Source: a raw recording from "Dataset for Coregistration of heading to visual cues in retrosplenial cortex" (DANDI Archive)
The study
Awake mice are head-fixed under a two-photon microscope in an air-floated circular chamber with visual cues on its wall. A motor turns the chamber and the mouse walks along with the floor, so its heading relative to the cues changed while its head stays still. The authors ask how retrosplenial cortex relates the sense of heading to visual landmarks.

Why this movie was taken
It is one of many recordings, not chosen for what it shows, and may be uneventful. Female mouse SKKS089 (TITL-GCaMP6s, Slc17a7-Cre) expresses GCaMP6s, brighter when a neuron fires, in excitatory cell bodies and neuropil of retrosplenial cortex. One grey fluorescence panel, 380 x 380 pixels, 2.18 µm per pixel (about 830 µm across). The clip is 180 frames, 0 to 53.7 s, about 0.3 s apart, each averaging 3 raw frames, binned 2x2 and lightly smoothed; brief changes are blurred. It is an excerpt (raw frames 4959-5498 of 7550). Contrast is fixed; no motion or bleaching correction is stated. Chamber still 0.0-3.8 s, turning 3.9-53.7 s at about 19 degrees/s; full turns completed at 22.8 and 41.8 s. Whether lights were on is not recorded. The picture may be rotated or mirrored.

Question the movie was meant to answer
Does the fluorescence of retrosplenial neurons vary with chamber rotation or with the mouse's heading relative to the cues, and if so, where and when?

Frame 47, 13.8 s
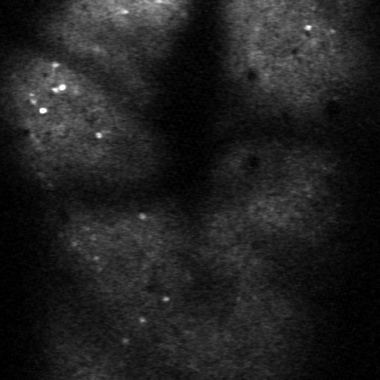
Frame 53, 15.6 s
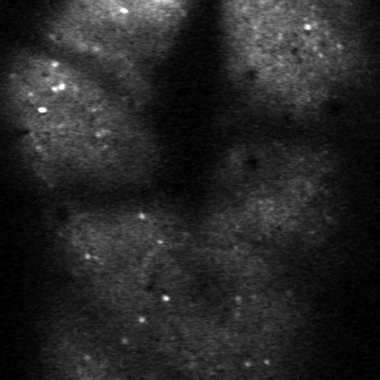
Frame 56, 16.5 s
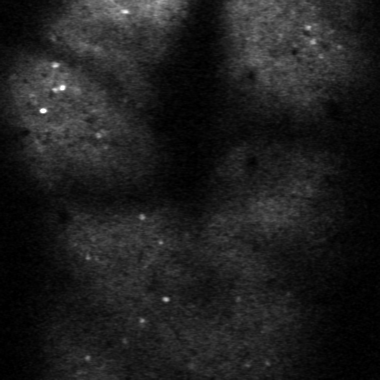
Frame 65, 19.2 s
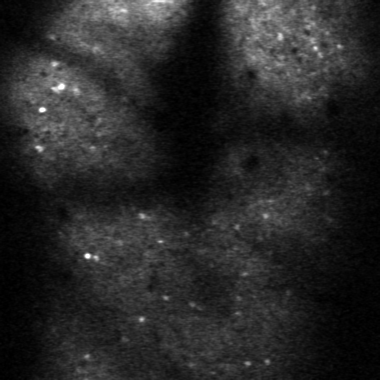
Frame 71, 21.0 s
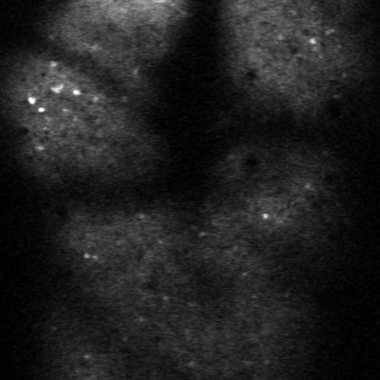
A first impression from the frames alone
Three neighbouring neurons light up in a repeating order, A then B then C, about every 7-10 s. Seen in frames: A is bright at 9-13.8 s, B at 18.3 s and C at 19.8-21.3 s. The order then repeats: A 22.8-25.8, B 25.8-28, C 29.1-30.6; A 32.1-33.6, B 33.6-35.1, C 36.6; A weakly 38.1-39.6, B 42.9-44.1, C 44.4-45.9; A 48.9-51.9, B 51.9-53.7. The notes treated each cell alone and rejected heading tuning because each fired at several headings; the conserved order was not described. Neighbours overlap and the cycle is shorter than the 19 s turn. Inference: either a slow neuronal sequence linked to the surge cycle, or three cells at three depths swept in turn by a repeating axial movement (slow drift, slip at B, reset at C). B often peaks when focus slips, so the depth reading is a serious rival. Either would create apparent sequence coding, so it matters.

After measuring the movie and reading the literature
Neuron "sequence" probably shaped by repeated focus slips
Three nearby brain cells light up in a loosely repeating order, but the order goes along with a repeated sliding and resetting of the tissue under the microscope, so this clip cannot show a neuronal sequence, although at least one of the cells also shows real activity.

Depth was not measured: there is no z-stack, structural channel or body video. What follows is therefore a weighing of indirect evidence.

The three cells are real and their order is visible but loose. B tends to follow A by 2.7 s and C to follow B by 2.1 s. Around the five clearest slips the strict order holds in 3 of 5, or 4 of 5 using the peak list; around eight slips it holds in 4, one counted twice. Shifted traces give p=0.03-0.06, and 54% of triplets among the most variable cells score higher.

What repeats clearly is a change of the image. Texture without active cells climbs slowly, jumps and resets, alike in both halves of the field. Frames at 18.6, 28.5, 35.1, 43.2 and 53.1 s resemble one another more than frames just before them, in 3 of 3 patches, unmatched by any of 138 time shifts. Distant dark holes follow the same course. C is bright when the measure is low, A in the middle, B when high. A ramp and reset through those levels would give A, B, C.

Cells also vanish abruptly. All 11 falls faster than GCaMP6s usually decays (established knowledge), in 7 of 59 cells, lie beside a dip; with looser thresholds this drops to 35 of 48 and 64 of 117. Two other movies with dips agree: 7 of 7 and 6 of 7. The regular cycle itself appears in 0 of 5 other movies.

Several measurements go the other way. Of the trio only A falls that fast; B and C fall at rates calcium allows. A switches on at 8.7 s with little change in the measure, and is dim later at a similar value. C follows neuropil surges. Removing texture abolishes the order, but simulated neuronal sequences locked to the slips lose much of theirs too (1.31 to 0.59), and texture predicts cells in movies without slips. The regression cannot tell focus from movement-linked firing.

I therefore hold focus movement as the main cause of the order at 65%, and movement-linked firing at 25%. That stepping causes the slips is inferred. Half-turn visual drive is not supported, but 2.6 turns is little.

The passages read of the paper correct XY motion only and describe neither slips nor sequences. The nearest paper, PMC7318612, reports axial artefacts in boutons and expects little in somata. Left as new is one example of slips accompanying an apparent somatic sequence. A z-stack would settle it.

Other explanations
1. Real activity locked to the movement cycle (ramp, reset, response): about 25% as the main cause of the order, and likely a part (about 60% for at least one cell: A's onset at 8.7 s, C's surge-linked slow decay). The regression cannot exclude it (synthetic control).
2. Visual landmark response to paired symmetric cues every half turn (about 9.5 s): about 5%. The paper uses such cues; this clip's layout is not recorded. Second-harmonic R2 0.18, 0.25, 0.16, shift p 0.56, 0.71, 0.62; slips not locked to heading or half-heading (p 0.73, 0.26, n=8). Only 2.6 turns, so weak power.
3. Internally generated sequence independent of movement: about 3%.
4. Chance ordering by post-hoc choice: p 0.03-0.06 before selection, and 54% of triplets score higher; a real contributor.
5. Lateral motion alone: rejected for B (cross-validated r 0.20), contributes to C (0.65).
6. Processing: averaging of 3 frames and excerpting blur events and truncate the last cycle but cannot make an order; display clipping limits peak heights. The single optical plane (a projection of depth changes into brightness) could produce it, and is the main explanation above.

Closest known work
Nearest: PMC7318612 (opened). Axial shifts of several microns in running mice change fluorescence and alter apparent correlation with running; corrected with a vessel marker. Same: axial movement shapes apparent activity. Differs: synaptic boutons in V1, and it states that somata change relatively little. Left as new here: only an example in which repeated slips accompany an apparent order among somata.
PMC10781645 (opened): minute-scale oscillatory sequences in medial entorhinal cortex, not seen in visual cortex or parasubiculum. Same: slow ordered cycles; differs in area, period and involvement of most cells.
PMC10082791 (source, opened): visual-type responses with two peaks per turn under symmetric cues; heading-locked, unlike this.
PMC7906988 (search result only; not opened): place-cell imaging in head-fixed mice on an air-floating track.

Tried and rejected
Heading tuning, first and second harmonic: not significant. Slips locked to heading: not shown. XY shift as sole cause: rejected for B. ABC against other triplets: ordinary. Regression of left-patch texture (score 0.83 to 0.13, p=0.67) or dark holes (0.83 to 0.35, p=0.37; distant holes only 0.38, p=0.29) removes the order, but is rejected as decisive because synthetic neuronal sequences lose order too. Checks failed wholly or partly on script errors and were rerun.

